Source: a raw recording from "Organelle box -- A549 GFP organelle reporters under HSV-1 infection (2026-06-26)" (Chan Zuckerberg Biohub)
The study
Live A549 human lung adenocarcinoma cells, each well carrying one GFP-tagged organelle marker, are left uninfected or infected with mCherry-tagged herpes simplex virus 1 (HSV-1) at MOI 3 and filmed on a spinning-disk confocal.

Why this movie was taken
It is one of 32 infected fields (wells B1, C1) with this marker, alongside 9 uninfected fields (A1), collected to follow organelles during infection; it was not chosen for what it shows. This field is in infected well C1. Top left: GFP-tagged NPM1, a nucleolus marker, as a maximum projection that may not span the full cell depth. Top right: label-free phase reconstructed from brightfield, one plane. Bottom left: viral mCherry, which fills infected cells, one plane. Bottom right: Hoechst (DNA), one plane. Seven frames, at 0, 3, 6, 9, 12, 15 and 18 h after virus was added; 0.352 µm per pixel. Contrast is fixed, fluorescence is shown with gamma 0.7, and the brightest parts can saturate. Bleaching, drift and focus are uncorrected. Cells can move, divide or detach unseen between frames, and fields of one well may overlap.

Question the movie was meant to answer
Do the NPM1 signal, DNA stain, cell shape and viral mCherry change over 18 h after virus is added, and if so when and in which cells?

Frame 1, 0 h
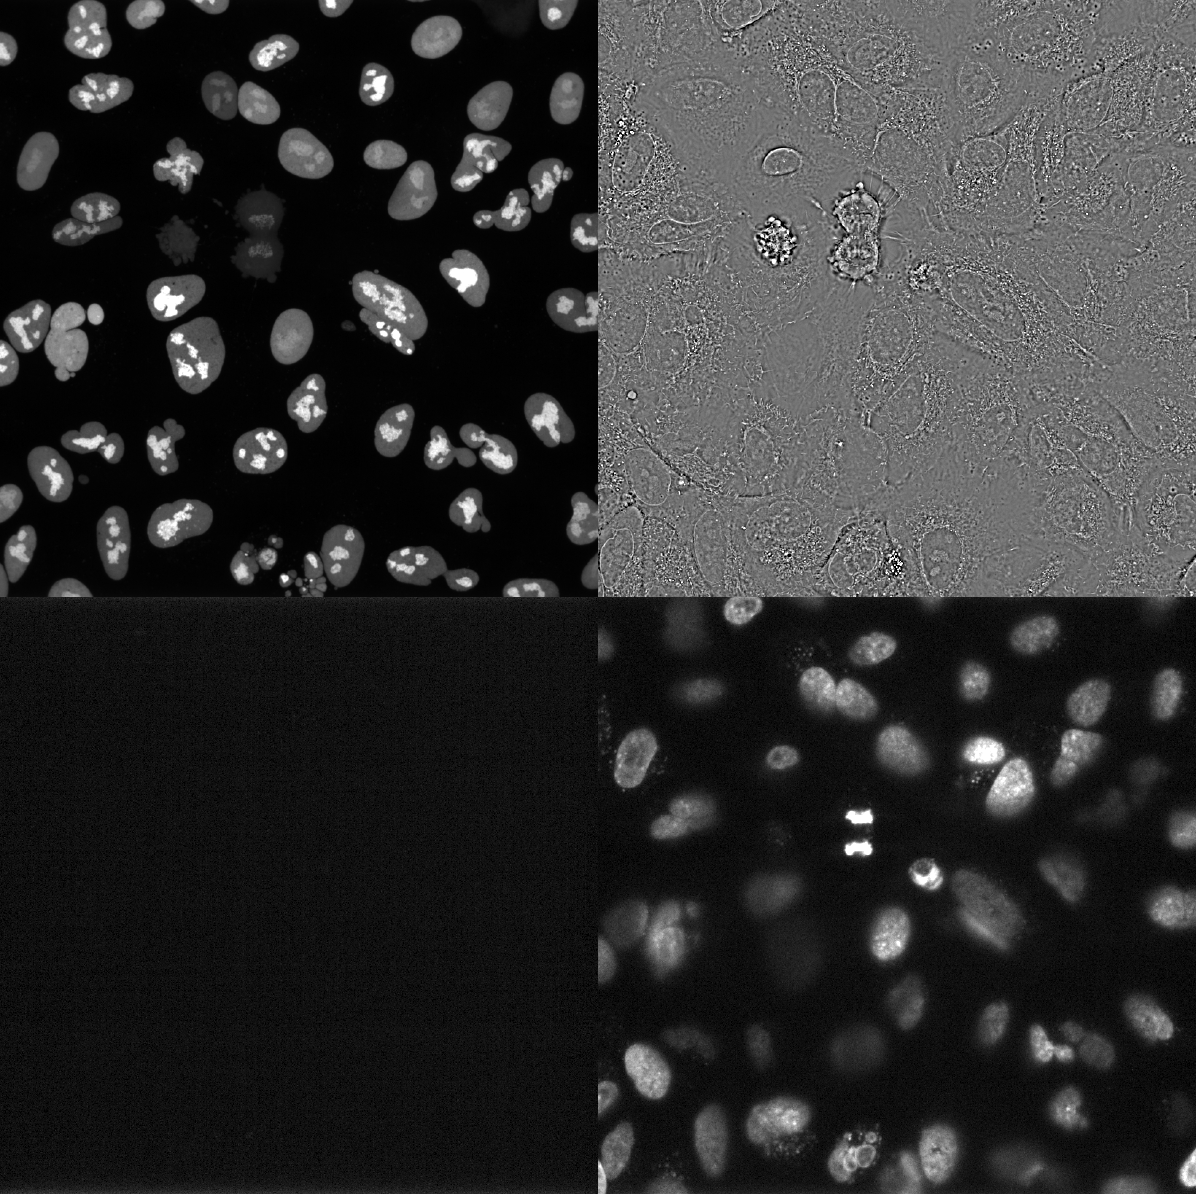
These A549 cells carry NPM1, a ribosome-assembly factor and histone chaperone that concentrates in the granular outer part of the nucleolus and exchanges with a nucleoplasmic pool. That condensed state depends on continuing rRNA production. HSV-1 delivers its genome into the same nucleus and uses the host's RNA polymerase II; in other work its replication compartments expand, push chromatin to the nuclear edge and disrupt nucleoli. The experiment asks whether, and in which cells, that happens here, with mCherry reporting viral gene expression.

At 0 h no cell has detectable mCherry, so this is effectively the pre-expression baseline. Most nuclei hold bright, irregular NPM1 nucleoli over a dimmer nucleoplasm, but several smooth oval nuclei already have mostly diffuse NPM1 with weak nucleoli. Many others are lobed, budded or fragmented. This variation, whether from clone, expression level or stress, precedes viral expression and cannot be credited to it.

The population is cycling: one pair of daughters is in late anaphase or telophase, with two compact Hoechst plates, a furrowing cell body and NPM1 released through the cytoplasm, faintly enriched at the chromosomes, as expected when nucleoli disassemble in mitosis. A rounded, blebbed neighbour with faint NPM1 and little in-plane DNA is probably dying, as is a cell with a condensed, ring-like nucleus.

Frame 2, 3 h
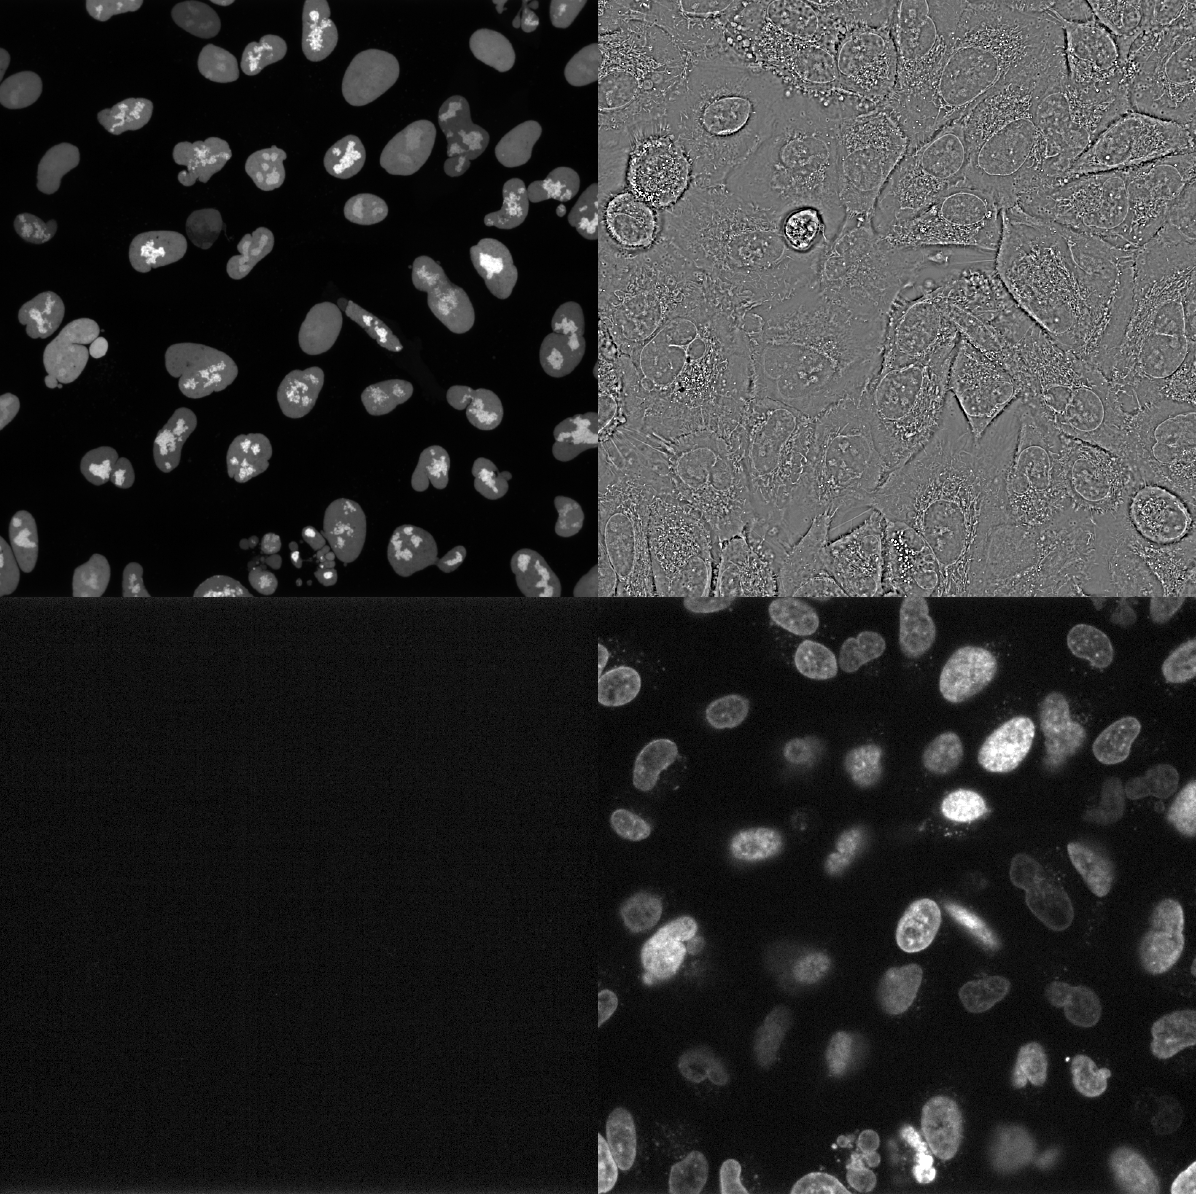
The virus has had time to enter and, in other work, to begin immediate-early transcription, but no cell shows mCherry above background. Reporter output is still undetectable, which does not mean the cells are uninfected.

Nucleoli mostly persist, so NPM1 still condenses there. In many nuclei, though, they look dimmer and lacier than the solid masses at 0 h, and the typical nucleolus-to-nucleoplasm contrast has fallen by about a fifth. One lobed nucleus beside others like it keeps a compact, bright nucleolus. Two other infected fields fall by a similar amount, whereas three uninfected fields imaged the same way change by only about a tenth, in either direction. Bleaching is therefore an unlikely main cause; slowed rRNA production or early viral stress could loosen the nucleoli.

Several cells have rounded up or pulled in their edges. Two rounded neighbours still have interphase nuclei, one with nucleoli, so they are not in mitosis; weakened adhesion is likely. Hoechst now outlines many nuclear rims and nucleolar holes, but a focus shift could produce this, so chromatin margination is unproven. The dividing pair has left mitosis, with daughters I cannot identify confidently. The blebbed cell has probably become the compact, NPM1-poor sphere nearby.

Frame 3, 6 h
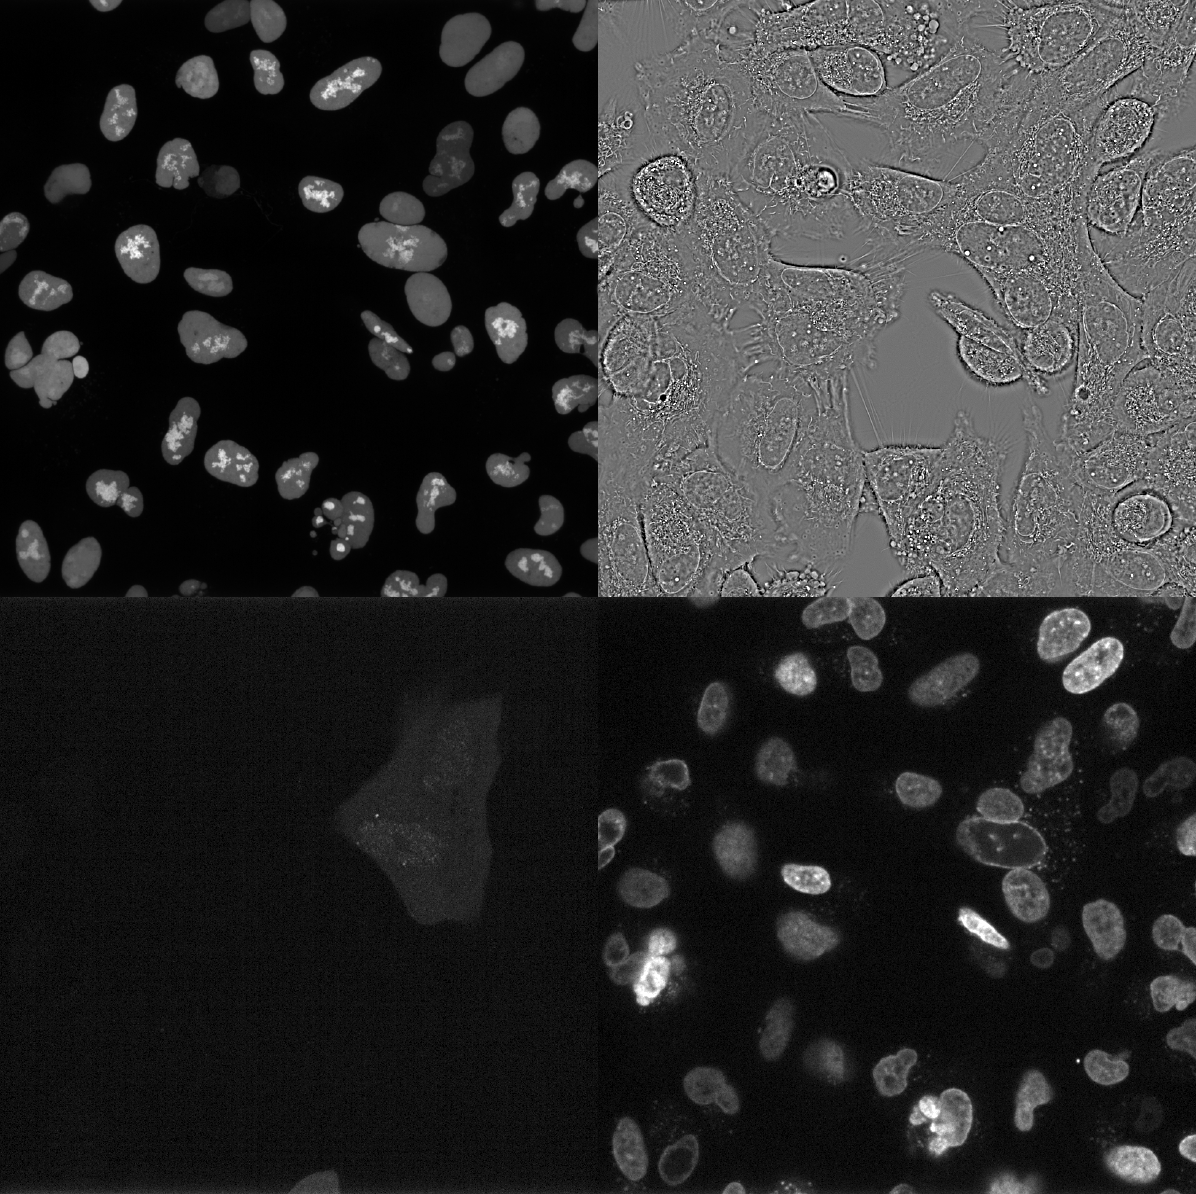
HSV-1 gene expression has now become detectable. Between 3 and 6 h a weak mCherry signal appears in one polygonal territory, probably more than one cell, and in a second cell at the field edge. At MOI 3 many more cells are probably infected but still below detection.

Inside the territory, one very large nucleus has lost Hoechst from its interior, leaving a thin rim and a few internal foci, while touching nuclei stay filled. Focus alone is therefore an unlikely cause. Expanding viral replication compartments are probably pushing host chromatin outward, yet NPM1 still condenses there as a lacy central nucleolus. In the adjacent lobed nucleus, probably the one seen at 3 h, NPM1 has dimmed more than in neighbours. Granular mCherry marks both nuclei.

Two other nuclei, one in a rounded cell, have rim-like Hoechst and diffuse NPM1 but no visible mCherry, so chromatin change may precede reporter detection, or reflect stress. Cells have also pulled apart, opening gaps crossed by retraction fibres, including many without detectable mCherry.

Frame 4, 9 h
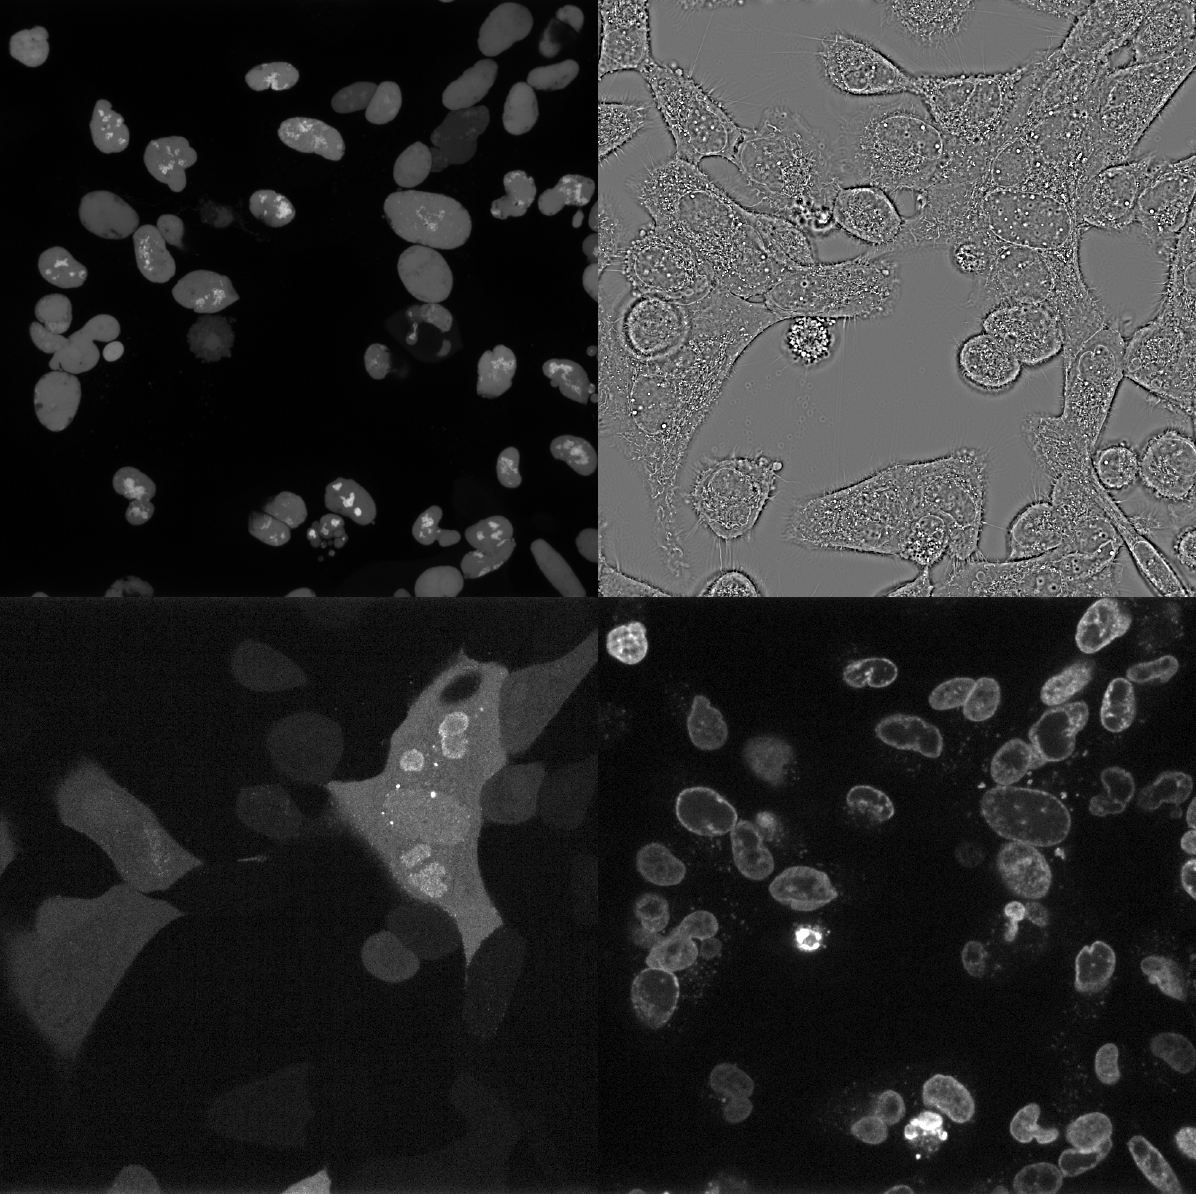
Viral gene expression has spread and intensified. mCherry now marks roughly a dozen or more cells at very different levels, as expected when infections start and progress unevenly. The first territory is far brighter and shares continuous signal around several nuclei, suggesting a multinucleate cell or virus-driven fusion. Three nuclei there concentrate mCherry. In the lobed one, mCherry fills an interior cleared of Hoechst, probably a replication compartment, and NPM1 has dimmed with little nucleolar signal left. The very large nucleus keeps a thinner NPM1 remnant and little mCherry enrichment. An oval hole in the mCherry at the territory's edge overlies a Hoechst-filled nucleus. An mCherry-negative cell bordered that side at 6 h, so the hole is more likely an overlapped neighbour than a nucleus sharing this cytoplasm.

Elsewhere, two newly positive cells have diffuse NPM1 and rimmed chromatin, whereas weaker or negative cells more often retain nucleoli. That fits nucleolar loss advancing with infection, although some nuclei were diffuse at 0 h.

Adhesion is failing broadly, with gaps growing from about 4% to 17% of the field. NPM1 spreads thinly through an angular body overlapping a rounded, weakly positive cell whose own nuclei stay sharply bounded. Dense, twisted DNA beside them suggests a dying neighbour, probably the narrow, dense-nucleus cell of 6 h. A blebbed cell with condensed DNA and no visible mCherry is probably dying too.

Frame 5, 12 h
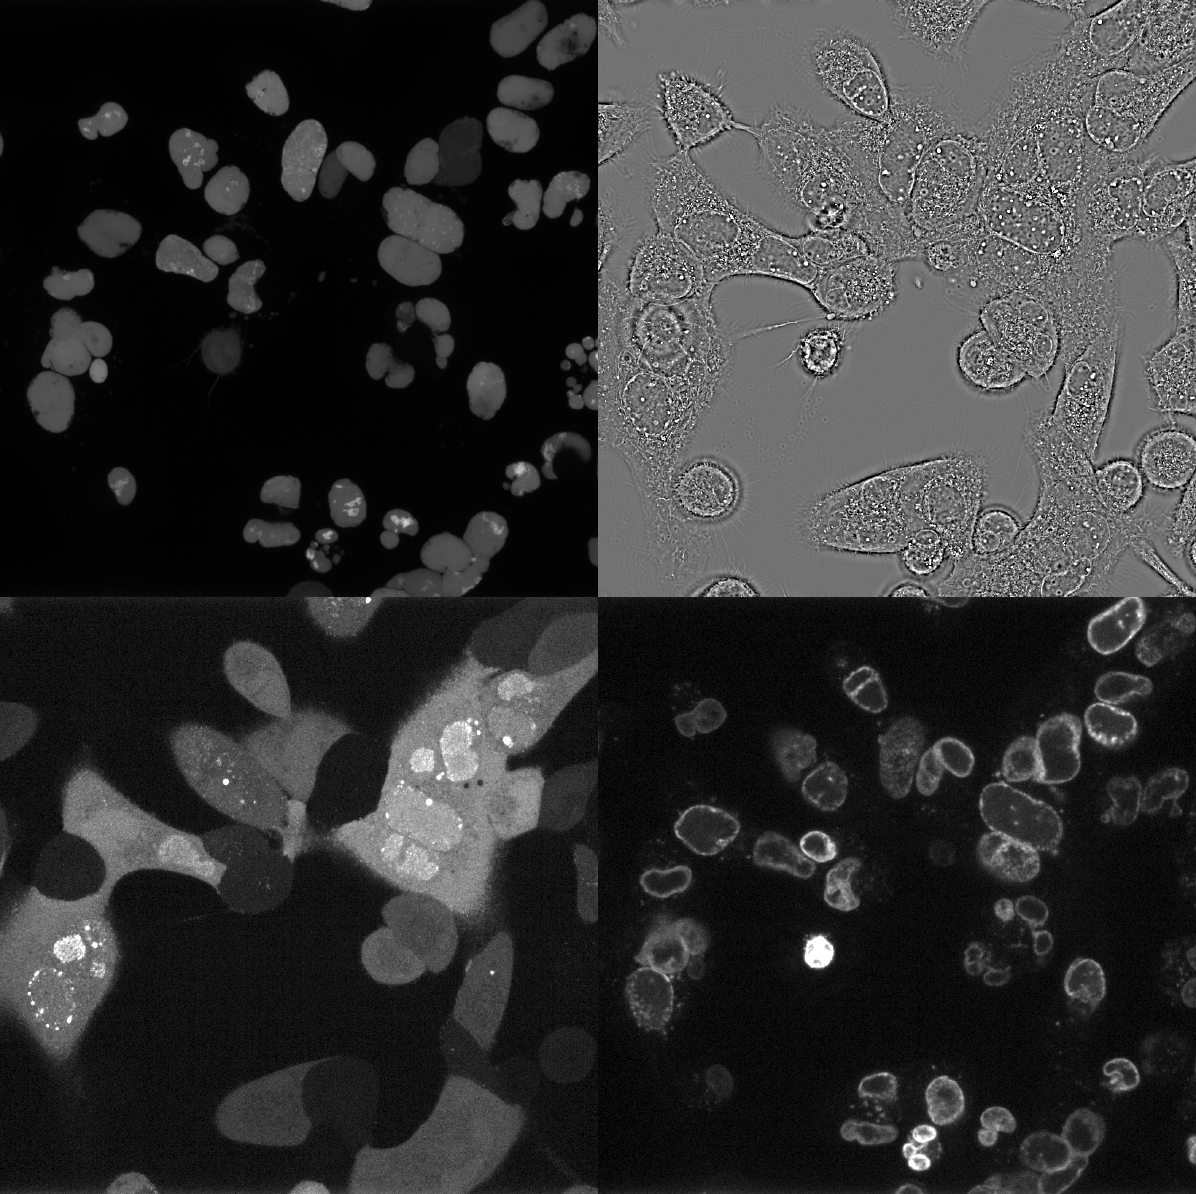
Infection has moved into a later nuclear stage. mCherry has risen in most positive cells. A formerly dim neighbour now holds two nuclei and nearly matches the multinucleate territory, but a faint seam between them shows that similar brightness is not yet shared cytoplasm. Signal concentrates in several nuclei on both sides, and the mCherry-poor oval seen at 9 h is no longer evident. In a second cluster that was evenly filled at 9 h, mCherry now fills one nuclear interior and forms bright puncta around another, whose Hoechst rim is beaded. These could be sites of viral protein assembly, but the fusion partner of mCherry is unknown.

NPM1 has largely dispersed in strongly positive cells. The very large nucleus shows only specks in place of its lacy remnant, while Hoechst is rimmed in more nuclei. Compact nucleoli persist mainly in dim or negative cells, supporting loss with progression. Yet some nearly mCherry-negative cells also have diffuse NPM1 and rimmed chromatin, so the reporter does not mark stage reliably.

More cells have rounded, and gaps now cover about a fifth of the field. The spiky, mCherry-negative cell's DNA has collapsed into a solid sphere. A cluster of small NPM1-bearing nuclei at one edge, some with bright nucleoli and none strongly condensed, fits a micronucleated cell.

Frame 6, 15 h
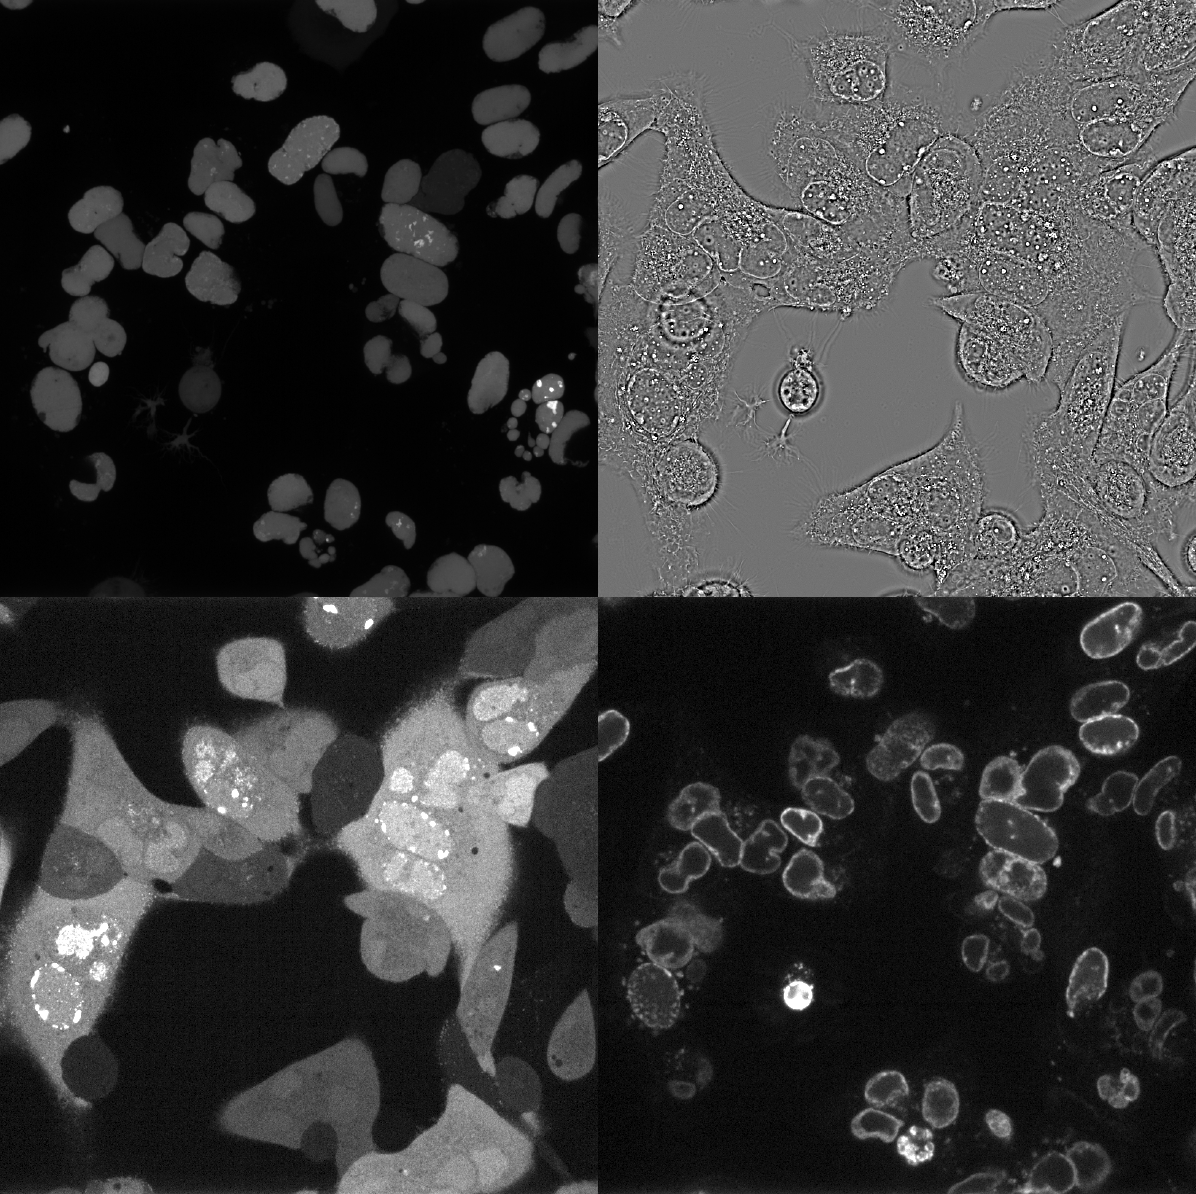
NPM1 dispersal now reaches most of the field. The share of nuclei without clear nucleolar contrast roughly doubles, from about a third to three quarters, and includes many dim cells, so nucleolar loss no longer tracks reporter level closely. The very large nucleus is an exception: bright NPM1 clumps are visible where only specks were seen at 12 h. NPM1 may have recondensed, or clumps may have moved into the imaged depth. At the field edge, one cell with mCherry patches now has NPM1 throughout its body, an early sign of leakage from the nucleus.

mCherry has risen in most positive cells and is assembling into larger structures. In the second cluster, puncta around one nucleus have grown into patches, and those around the very large nucleus, few and small at 12 h, have nearly tripled in total area. An oval cell with a few specks has gained dense granular clusters. These are probably viral protein accumulations or assembly sites.

A dark gap now lies between the first syncytium and its bright two-nucleus neighbour, so they have probably not fused. Elsewhere, a dim positive cell and its nearly negative neighbour form one evenly filled body, and nucleoli in the negative part have dispersed. Fusion or independent reporter onset could explain this.

Rounding is not one-way, since a weakly positive rounded cell has flattened again. The spiky cell remains condensed, leaving NPM1-bearing branched remnants on the substrate.

